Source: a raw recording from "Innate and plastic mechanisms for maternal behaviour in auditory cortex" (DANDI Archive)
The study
Mouse pups away from the nest emit ultrasonic distress calls, and virgin females can learn to retrieve them while co-housed with a mother and litter. The authors imaged calcium in excitatory or inhibitory neurons of female auditory cortex while playing tones, pup calls or calls morphed in tempo, to ask how much call sensitivity is innate and how experience and oxytocin shape it.

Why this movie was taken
It is one of many recordings collected to compare cortical responses across stages of pup experience; it was not chosen for what it shows and may be uneventful. Virgin female NV33 (C57BL/6) was imaged in vivo after 5 days of co-housing. Prototypical calls, with the most common interval between syllables, were played; sound times are not stored. One grey two-photon panel shows a calcium indicator (type not recorded) in inhibitory neurons; a cell brightens as calcium rises with firing. The clip is an excerpt (raw frames 740-973 of 1220), 0 to 58.62 s, about 0.26 s per frame. A 5-frame running mean (1.3 s) and slight smoothing blur fast changes; fine flickering grain is photon noise. Contrast is fixed. Motion and bleaching are uncorrected. Scale is not recorded.

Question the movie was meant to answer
Do inhibitory neurons change brightness while prototypical pup calls are played, and if so which cells and when?

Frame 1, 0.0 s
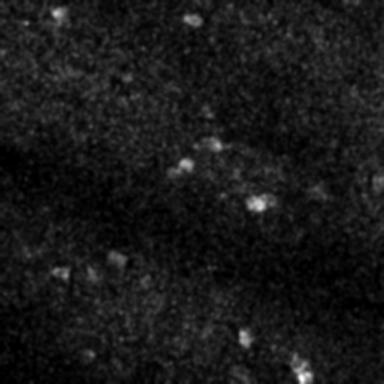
Inhibitory neurons of the auditory cortex are being filmed here in a virgin female after five days of living with a mother and litter. GABA-releasing interneurons are a minority of cortical cells, and the frame fits that: about a dozen and a half indicator-filled cell bodies lie scattered, some touching in pairs, in a faint haze that is probably their dendrites and axons plus out-of-focus cells. One central cell extends short processes from both sides of its soma. The dark band crossing the tissue is probably the shadow of a surface blood vessel.

In auditory cortex generally, sound-driven thalamic and local excitatory input makes interneurons fire; calcium enters through voltage-gated channels, the indicator brightens, and released GABA limits how strongly and how long excitatory neurons respond. The calls played here have the typical syllable timing, so the test is which interneurons they recruit in a female gaining pup experience.

For now the cells differ widely in brightness: the brighter member of a central pair and a cluster at the tissue edge stand out, while several neighbours are barely above the haze. One frame cannot separate ongoing firing from indicator level or focal depth, so this serves as the reference rather than a known resting state.

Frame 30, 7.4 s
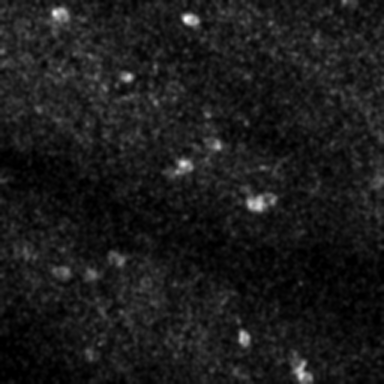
Individual interneurons are changing their calcium at different times, rather than the population rising together. A small soma upslope of the central group, barely above the haze at first, brightens modestly by 1.3 s, dips, peaks near 4 s, dips again around 6 s and is bright again at 7.4 s. The two cells farthest from the vessel shadow stay nearly level until about 5 s and then climb, one of them to about twice its starting signal and the other less. The central pair varies only modestly and most other cells stay level, which argues against a field-wide focus or laser change, so these cells probably fired bursts that drove calcium entry faster than it could be pumped out.

Meanwhile the central cell with processes dims toward 6.1 s and its processes fade, through reduced firing or a slight tissue shift. The dim member of the brighter pair now shows a ring, as expected when indicator is excluded from the nucleus. Without sound times, call-evoked and spontaneous firing cannot be told apart.

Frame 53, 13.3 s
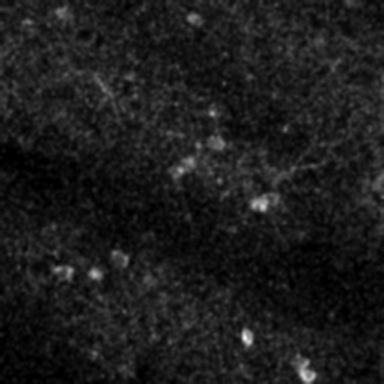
Several interneurons now lose calcium signal in turn while the plane is still steady. The two distant cells crest near 8 s and decline by about 10-11 s, and the small soma upslope of the central group fades from about 8.4 s to near the haze by about 11 s, while the central pair and the brighter pair change much less. Below the shadow, a cell at the end of the row does the opposite, flaring briefly to a few times its former signal around 8.4-9.5 s. Firing that stops, or starts briefly, with pumps and exchangers clearing calcium afterwards, fits these local changes, although a slight shift in depth could bring the row cell into view.

The later change, mostly between 12.3 and 13.3 s, is probably the brain moving through the focal plane. Somata far above the vessel shadow dim together, thin neurites come into view near them and beside the brighter pair, and cell outlines shift sideways together. An edge-cluster cell now shows a hollow centre, as a different slice through its nucleus would. Below the shadow, a soma in the left trio brightens, but a tilting plane could do this as well as firing.

This shift makes focus a stronger alternative for some earlier brightness changes, including the central cell's vanished processes. No convincing call-driven, shared response emerges.

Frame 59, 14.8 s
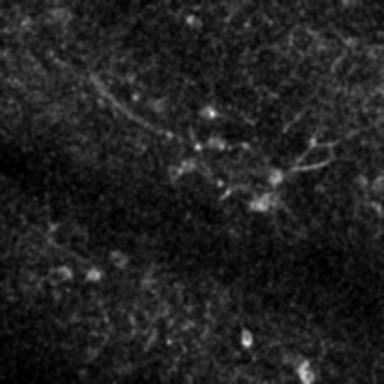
The imaging plane is now passing through a different slice of tissue, so this interval shows the interneurons' wiring more than their firing. Beside the brighter pair, a branching dendrite appears first, and the soma it runs to rounds up only from about 14.1 s. Farther along, a lone spot lengthens into a streak, as a process does when the plane moves from cutting across it to lying along it. A calcium rise would brighten a neuron without changing which segments are in view. On the far side of the central group, a long process also emerges, with bright points near its end that may be varicosities. The central pair stays faint and patchy and most of the left trio fades, though one of its cells remains bright.

A soma just beyond the upper central cell, almost invisible until now, brightens and broadens as these processes sharpen, so it is probably being brought into focus. It is a different cell from the small soma followed earlier, which lies farther toward the two distant cells and stays near the haze. The mouse probably moved. In other work movement activates some interneurons in auditory cortex (PMC6751373), so firing may be mixed in, but no call response can be isolated.

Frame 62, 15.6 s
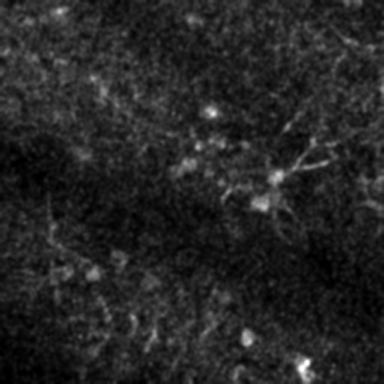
The tissue is still moving through the imaging plane, so different parts of the interneurons are being sampled and their firing remains hidden. The long process beyond the central group drops out progressively: its end nearest the group fades first, the farther stretch is still visible at 15.1 s, and only a couple of bright spots remain by 15.6 s. An obliquely running neurite would leave focus this way. Falling calcium could dim it too, but would not explain the faint soma-like patch emerging by the vessel shadow, or the neurites sharpening near the left trio and farther below.

The lone soma near the edge cluster changes from a ring to a dimmer, filled profile, probably because the plane has left its nucleus for cytoplasm above or below. The brighter pair keeps its branching dendrite and gains fine processes on the vessel side. An edge-cluster cell brightens, but its outline changes as well, so a calcium rise is possible but unproven. No call-driven response can be identified.

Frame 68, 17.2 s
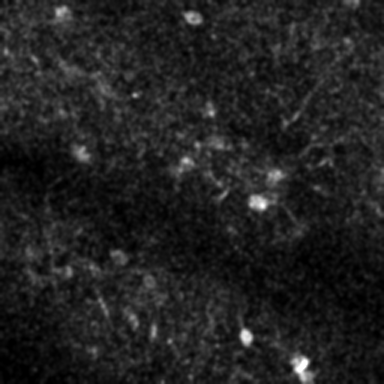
The tissue is probably sliding back toward its earlier depth, bringing interneuron cell bodies into focus while their dendrites leave it. The branching dendrite beside the brighter pair stays joined to its soma until about 16.6 s. Its stretch next to the soma then fades, and by 17.2 s only detached outer pieces remain. Clearance of calcium could dim a dendrite, but at the same time a neighbouring oblique process lengthens, short processes below the vessel shadow are at their clearest around 16.5 s, and the two somata far above the shadow that faded around 13 s strengthen again, one as a clear ring around its nucleus. The patch beside the shadow also becomes more soma-like. Regions therefore leave this depth at different moments, as a tilted plane would produce.

The lower member of the brighter pair and the lone soma near the edge cluster brighten clearly, mostly after 16.4 s. Both could be firing, but the lone soma also gains a faint process, so refocusing is at least as likely. The soma just beyond the upper central cell dims and shrinks, as it would if the plane were leaving it, while the small soma toward the two distant cells remains out of sight. No call response can be separated from this motion.

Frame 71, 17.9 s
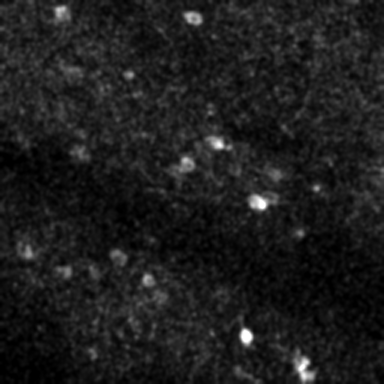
The slice of cortex in focus has largely returned toward its pre-movement depth, so interneuron somata replace neurites across the tissue. The long oblique process, the branching dendrite's remaining pieces and the short segments below the vessel shadow all fade. Meanwhile the upper central cell sharpens into a bright soma, its lower neighbour shows a ring around its nucleus, and the dim member of the brighter pair regains its ring. Cells below the shadow and the small soma toward the two distant cells also re-emerge, while the branching dendrite's soma, the patch beside the shadow and the soma just beyond the upper central cell fade. Calcium changes would not be expected to swap structures so consistently. The gradual cross-fade partly reflects the 1.3 s averaging, so the tissue may have settled faster.

The lone soma near the edge cluster is the better candidate for firing: it brightens further and is filled, although it was a ring before the movement. Its persisting process suggests its depth still differs, however, so neither its brightness nor the upper central cell's can yet be called a call response.

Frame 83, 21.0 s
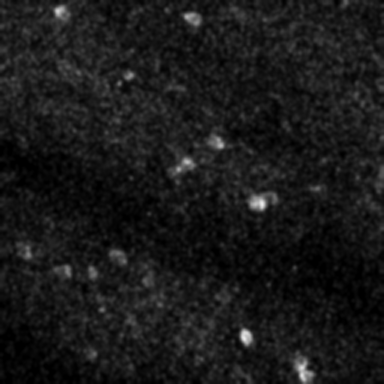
The upper central interneuron gives one of the clearer candidate firing events so far. Its soma brightens from 17.9 s, peaks around 18.9-19.5 s and falls below its starting level by 21.0 s, while the neighbouring central pair stays fairly steady. A small soma farther up, toward the two distant cells, rises and falls at nearly the same time. The lone soma near the edge cluster is already at its brightest at 17.9 s, filled and clipped by the fixed contrast, and loses about a quarter of its signal by 21.0 s. The outermost soma below the shadow crests near 18.7 s. Bursts followed by calcium clearance could produce these courses. The near-coincidence could reflect shared input, possibly a call, or arousal linked to the movement just ended, but without sound times that is a guess.

Focus remains a rival explanation, though a weaker one after about 18.4 s, when the fine texture of the surrounding haze is already back to its resting pattern. Small residual shifts are still likely: the patch beside the vessel shadow and the lone soma's process disappear, the dim member of the brighter pair shows a clearer ring, and below the shadow one soma fades as another sharpens.

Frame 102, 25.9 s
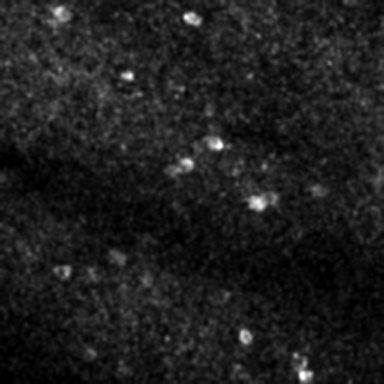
Several interneurons on both sides of the vessel shadow brighten together at the end of this interval, the nearest thing yet to a shared response. Until about 24.3 s the population is quiet: the small soma toward the two distant cells sinks almost to the haze by 23.6 s. It recovers slightly, then jumps to its brightest between 25.1 and 25.9 s. The upper central cell, already climbing by 25.1 s, one distant cell, the brighter member of the central pair and the lower edge-cluster cell also strengthen. Common excitatory input, from a call or arousal, could drive such synchrony.

Focus remains a serious rival. The outermost soma below the shadow fades and its neighbour becomes a ring, while a soma-like patch forms beyond the brighter pair. The lone soma dims gradually and regains its ring, so its earlier filled brightness probably owed much to depth. Whether the brightened cells now decay together, with outlines unchanged, will be the useful test.

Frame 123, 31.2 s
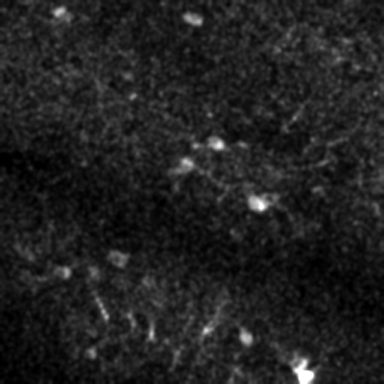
The shared brightening passes the test set for it, at least in part. The small soma toward the two distant cells, one of those distant cells, the upper central cell and the brighter member of the central pair stay bright to about 26.6 s, then dim together by 27.6 s, staying in place with broadly similar outlines and with no neurites coming into view. A brief common burst followed by calcium clearance fits best, although slight focus drift is not excluded. The upper central cell, ring-like at 29.4 s, brightens again at 30.2 s, with only a weak rise in the small soma. Neither event can be tied to a call.

Between 30.2 and 31.2 s the tissue probably moves again. Thin neurites appear below the shadow and across the far side of the central group, the upper central cell's two flanking processes return, and the small soma nearly vanishes. The edge cluster flares strongly, but its two cells do so in order: the lower one has already brightened by about 30.7 s, as the neurites are only starting to show, and the upper one, level until then, follows by 31.2 s. That early start suggests firing, perhaps linked to movement or arousal, yet it overlaps the plane change too closely to be sure.

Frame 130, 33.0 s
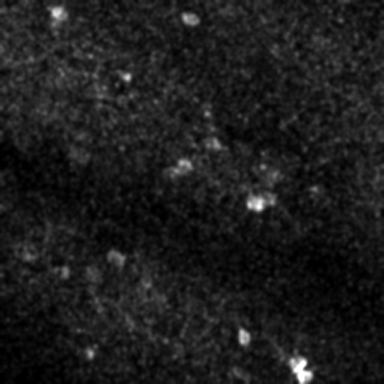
The cortex is probably settling back after another excursion through the imaging plane, which briefly exposed the interneurons' processes. Neurites below the vessel shadow and beyond the central group are clearest around 31.7 s, one of them visibly beaded. Many interneuron dendrites are beaded in other work, so this could be a dendrite or a varicose axon. These processes fade together between 32.3 and 33.0 s, while the dim member of the brighter pair re-emerges and a diffuse patch forms beside that pair. Calcium clearance alone would not exchange structures this way.

The upper central cell dims early, by 32.3 s, while its flanking processes are still visible, so falling calcium may contribute. The small soma toward the two distant cells returns at its old position only from about 32.8 s. Refocusing explains its reappearance, but it may also be gaining calcium, and the two cannot yet be separated.

The edge cluster stays bright after the neurites vanish, which makes a sustained calcium rise more plausible, though its outlines still change and a link to calls remains untestable.

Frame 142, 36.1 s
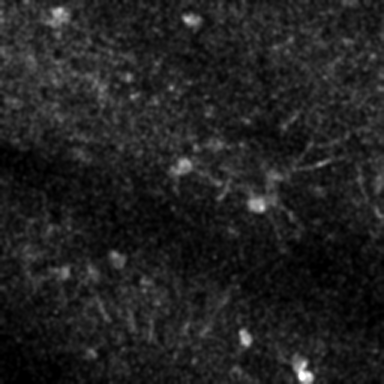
The imaged slice of cortex rests for about 1.5 s, then moves again toward the depth that shows interneuron processes. During the rest, the small soma toward the two distant cells keeps brightening to about 33.8 s, after the neurites have gone, and loses half its signal within about a second, before the next ones appear. A brief burst followed by calcium clearance fits this well. Both edge-cluster cells also lose brightness over this rest, as expected when a long calcium rise is cleared. Focus is not excluded, because the dim member of the brighter pair sharpens into a ring over the same period.

From 35.1 s the branching dendrite beyond the brighter pair emerges in pieces, followed by the soma-like patch it runs to. This repeats the order seen around 14 s, so the tissue probably returns to much the same depth, consistent with recurrent animal movement. Processes also come into view beside the central pair and below the vessel shadow, and the edge cluster's lower cell brightens again toward 36 s. The central pair's brighter member fills out, then shows a ring as these processes emerge, so firing cannot be inferred. No shared call response stands out.

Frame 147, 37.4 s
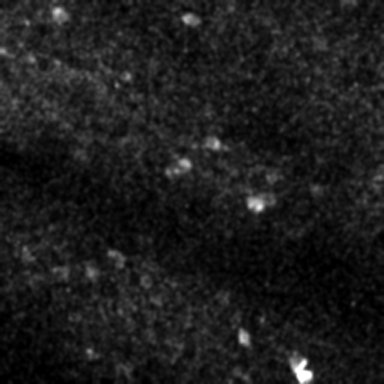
The imaged cortex is probably sliding back from the depth that exposed interneuron processes. The branching dendrite beyond the brighter pair thins by 36.6 s, losing the stretch next to its soma first and keeping a bright outer piece, then is nearly gone by 37.1 s, much as around 17 s. That soma-like patch and the neurites below the vessel shadow fade as well. A thin, beaded process below the distant cells instead becomes clearest around 36.9-37.1 s and then breaks into spots, as if the plane cut it obliquely.

Against this general loss, the edge cluster gains signal: its lower cell, already rising, is bright by about 36.6 s and stays so, and its upper cell fills in more weakly. The upper central cell brightens late, mostly from 37.1 s, with its two flanking processes returning. These could be firing, perhaps driven by arousal around movement, but refocusing can explain them too, especially since the upper central cell's processes return with its soma. The brighter pair and the two distant cells change little, so there is no population-wide response to link to a call.

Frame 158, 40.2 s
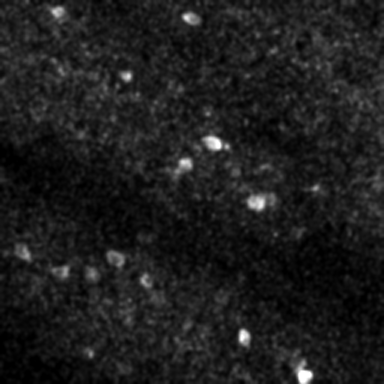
The upper central interneuron and the small soma toward the two distant cells are both gaining calcium signal, but on different schedules. The small soma brightens first, mostly between 37.4 and 38.9 s, then levels off and dims slightly. The upper central cell climbs throughout and is brightest at 40.2 s, about twice its starting signal. This continues the rise that began near 37.1 s, and after about 38.5 s the surrounding haze has its resting texture, so sustained or repeated firing is now more plausible. Unlike their shared rise near 25-26 s, the staggered timing suggests partly separate drives rather than one common input.

The edge cluster's two cells also separate. The upper one fades steadily from 37.4 s and is faint by 40.2 s, while the lower one dips near 38 s and then returns to its brightest so far at about 39.2 s. A second burst in the lower cell as calcium clears from the upper would do this.

Focus still contributes. Several somata below the vessel shadow sharpen into rings from about 39.2 s, as expected when the plane crosses their nuclei, and a spot beside the upper central cell, probably its process, becomes crisp. The lone soma near the edge cluster and one distant cell strengthen late, in step with that sharpening. No uniform, call-like response is evident.

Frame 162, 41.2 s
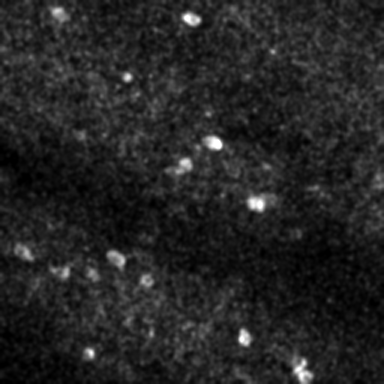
Interneurons on both sides of the vessel shadow brighten within about a second, making this one of the more widely shared rises so far. The upper central cell crests near 40.7 s. One distant cell gains about half again, the largest soma in the row below the shadow strengthens as much, and the outermost and ring-like cells of that row crest with it. The brighter pair's main soma rises less, and the lone soma is near its crest. Common excitatory input or arousal could recruit cells this way, but the rise is selective: the other distant cell and one trio cell do not join.

Tissue movement is a strong rival, because processes are just starting to show at the end. One isolated soma, well below the shadow, brightens stepwise from 40.4 to 41.2 s with little change of position. Building firing would do this, but so would a cell body moving into focus. In the edge cluster, the lower cell, filled at 40.2 s, hollows into a ring as its upper neighbour brightens and changes outline. Calcium clearance could dim the lower cell, but it would not by itself open a nuclear gap. The spot beside the upper central cell also vanishes by 41.0 s. The rise cannot be assigned to a call.

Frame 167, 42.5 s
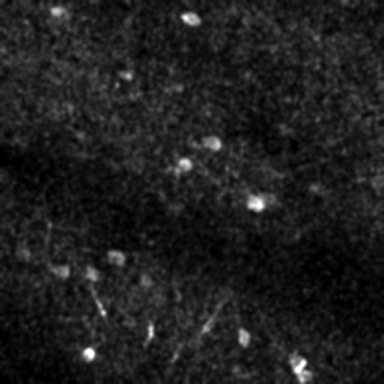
The cortex is moving once more into the depth that exposes interneuron processes, mainly below the vessel shadow. A process appears first as a short segment at 41.5 s, then extends back toward one soma in the row until the two look joined at about 42.2 s, so it is probably that cell's dendrite. It carries bright beads and ends abruptly, as if it leaves the plane there. Other neurites sharpen alongside it while the outermost soma and the ring-like cell fade, an exchange that falling or rising calcium alone would not produce.

The isolated soma keeps brightening and becomes a filled, round profile, levelling off by about 42.0 s. Because this coincides with the plane shift, it is weaker evidence of firing than I suggested at 41.2 s. The upper central cell dims steadily, which suits calcium clearance after its long rise, but the small soma and the lone soma dim too, so focus may contribute. No shared rise suggests a call response.

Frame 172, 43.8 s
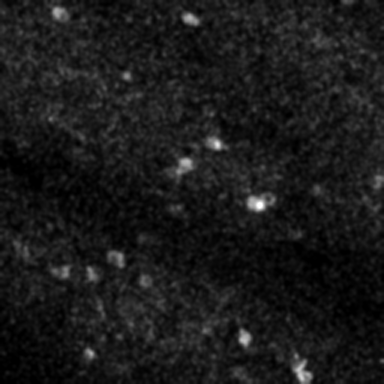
The cortex is probably settling back from the depth that exposed interneuron processes, so this interval again says more about position than firing. Below the vessel shadow, the beaded dendrite, the short bright process and the long oblique one fade together, mostly after 43.0 s, and only faint remnants persist at 43.8 s. Meanwhile the ring-like cell in the row and the dim member of the brighter pair regain clear rings around their nuclei. The 1.3 s averaging may stretch a quicker return.

The isolated soma shrinks and dims alongside these processes. Having risen and fallen with them, it probably passed through focus, so it should no longer count as a strong firing candidate; calcium clearance remains possible.

The upper central cell stops dimming and becomes a compact bright soma as a short process returns beside it, which refocusing could explain without renewed firing. The edge cluster's upper cell weakens while its lower neighbour opens into a ring. No shared rise suggests a call response.

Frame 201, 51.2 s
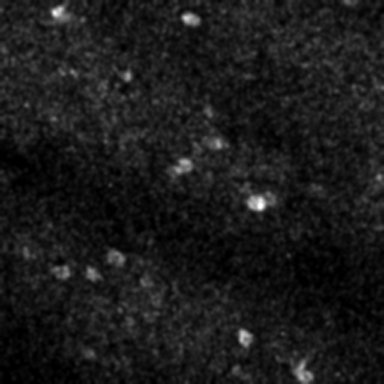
The upper central interneuron has probably fallen quiet, losing calcium over several seconds. It dims sharply to a faint ring by 45.1 s, is near the haze by 47.6 s, and regains only part of its signal by 51.2 s. No neurites sweep into view as they did in earlier excursions, which favours reduced firing and calcium clearance, although the ring suggests a small depth change.

A dip is shared by the brighter member of the central pair, the main soma of the brighter pair, the small soma and one distant cell, lowest around 46-47.6 s. The two bright somata each lose roughly a third of their signal. They and that distant cell recover together near 49 s. Less common input could cause this, but so could minor defocus. The upper central cell stays dim after those neighbours recover, so its loss is at least partly its own.

The other distant cell brightens by 46.3 s while its neighbours dip and is brighter still near 49 s, then falls briefly around 50.5 s and returns, making it a modest firing candidate. The lone soma and edge cluster hold fairly steady, and the isolated soma remains nearly absent. Cells therefore diverge during the dip, and the partial recovery near 49 s cannot be tied to a call.

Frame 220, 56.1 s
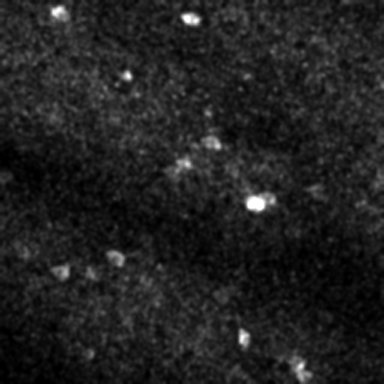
Two rises in interneuron activity follow each other here, with no neurites coming into view. The first crests near 52-53 s: both distant cells brighten, one of them by about half, together with the bright members of the central and brighter pairs and, more weakly, the small soma and the upper central cell. Most then fall back by about 54-55 s, as calcium clearance after a common burst would produce. The small soma and upper central cell become faint and diffuse together around 53.8 s, so a brief depth shift may add to their fall.

The bright member of the brighter pair is the exception. It declines only a little, then climbs again from about 54.5 s and is a solid, saturated profile by 56.1 s, in nearly the same place. Sustained firing, with calcium entering faster than it is cleared, would do this. The small soma jumps between 55.3 and 56.1 s and one distant cell strengthens with it, so a second shared drive is possible. The central pair has not joined, so recruitment is selective.

Focus still competes: the dim member of the brighter pair sharpens late, and the edge cluster changes outline. Without sound times, neither rise can be assigned to a call.

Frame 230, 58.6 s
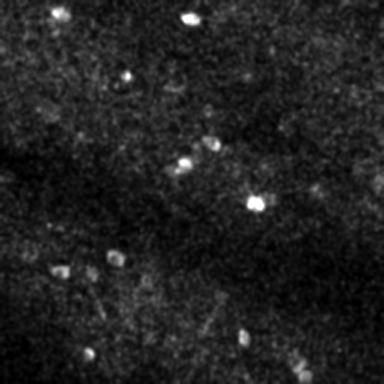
The late rise now spreads to more interneurons before the tissue moves. The brighter member of the central pair joins about a second or two behind the small soma: it strengthens from 56.6 s, is compact and bright by 57.3 s, and stays so. One distant cell climbs to its highest signal of the recording and the other is also high near 57 s, while the small soma stays bright. The brighter pair's main soma remains saturated, which fits sustained calcium but hides further changes. Because these gains come before neurites appear, common input or arousal with firing in several cells is plausible. The upper central cell opens into a ring and the brighter pair's dim member fades over the same period, however, so a depth change may contribute.

From about 57.9 s the plane again exposes processes below the vessel shadow. The isolated soma brightens abruptly between 58.1 and 58.6 s alongside them, as around 41-42 s; this repeat strengthens the focus explanation. The excerpt therefore ends with several candidate firing cells, but no response that can be assigned to calls without sound times and motion correction.

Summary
Auditory cortical interneurons receive sound-driven thalamic and local excitation. When they fire, calcium enters and the indicator brightens, and the GABA they release restrains nearby excitatory cells. Here a sparse set of these neurons changed brightness, sometimes singly and sometimes in groups. The upper central cell and the small soma toward the two distant cells rose nearly together around 19 s, with the lone soma bright just before, and again with several neighbours at 25-26 s, falling by 27.6 s. The small soma rose alone near 4 and 33.8 s. The upper central cell climbed from about 37 to 40.7 s, when a distant cell and several cells below the vessel shadow joined it, then faded to near the haze by 47.6 s. Both distant cells and the bright members of the two central pairs rose near 52-53 s. Most of these, with the small soma, rose again from 55 s, ending at or near their highest signals.

The tissue also moved repeatedly in depth (around 13-17.5, 31-33, 35-37.5, 41-44 and from 58 s), exchanging somata for dendrites. Many brightness changes therefore probably reflect position, and firing is inferred most safely between these excursions.

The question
This movie answers only partly. Some inhibitory neurons do change brightness during the recording. The best candidates are the upper central cell (bright at 41.2 s, dimmer and ring-like at 58.6 s), the small soma (faint at 0.0 s, bright at 41.2 and 58.6 s), the brighter pair's main soma (highest after 54.5 s) and one distant cell (peaks near 26.4, 52.7 and 57-58.6 s; another at 41.7 s overlaps movement). The shared rises at 25-27.6 s, 52-53 s and 55-57.5 s are the closest to population responses, because the fine texture of the haze, which changes clearly during excursions, then keeps its resting pattern. That check would miss small depth shifts. The movie does not show whether calls caused any of this: sound times are missing, motion is uncorrected, and the 1.3 s averaging hides response onset. The frame at 15.6 s, full of newly exposed neurites, shows how strongly depth changes compete.

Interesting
1. Two loose groups tended to vary together between excursions: the upper central cell with the lone soma and two cells below the shadow, and one distant cell with the brighter pair's main soma. Another recording of the same field in this mouse shows both groupings again. They may share input; electrical coupling, reported both within and between some interneuron classes (PMC5511827), is more speculative, and cells at similar depths could also brighten together after a small shift. Confidence is moderate for the grouping, low for the cause. Motion-corrected correlations over many trials, subtype labels and paired recordings would test this.

2. Some signals lasted several seconds: the upper central cell stayed raised from about 38 to 42 s, and the brighter pair's soma rose from about 51 s and stayed high to the end. Arousal or neuromodulation could sustain firing, although slow indicator decay or depth could mimic it. Confidence is moderate for the brightness change, low for the cause. A calcium-insensitive second fluorophore, pupil tracking and oxytocin receptor blockade would help.

3. Tissue excursions recurred, exposing the same branching dendrite around 14 and 35 s. The edge cluster's lower cell flared as one began near 30.7 s and again from 36 s, staying bright to 40 s after the neurites had gone, so movement-linked firing is plausible there. Probably the mouse moved, perhaps in reaction to sound. Confidence is high for the shift, low for any call link. Synchronised body video, sound logs and silent control trials would test it.

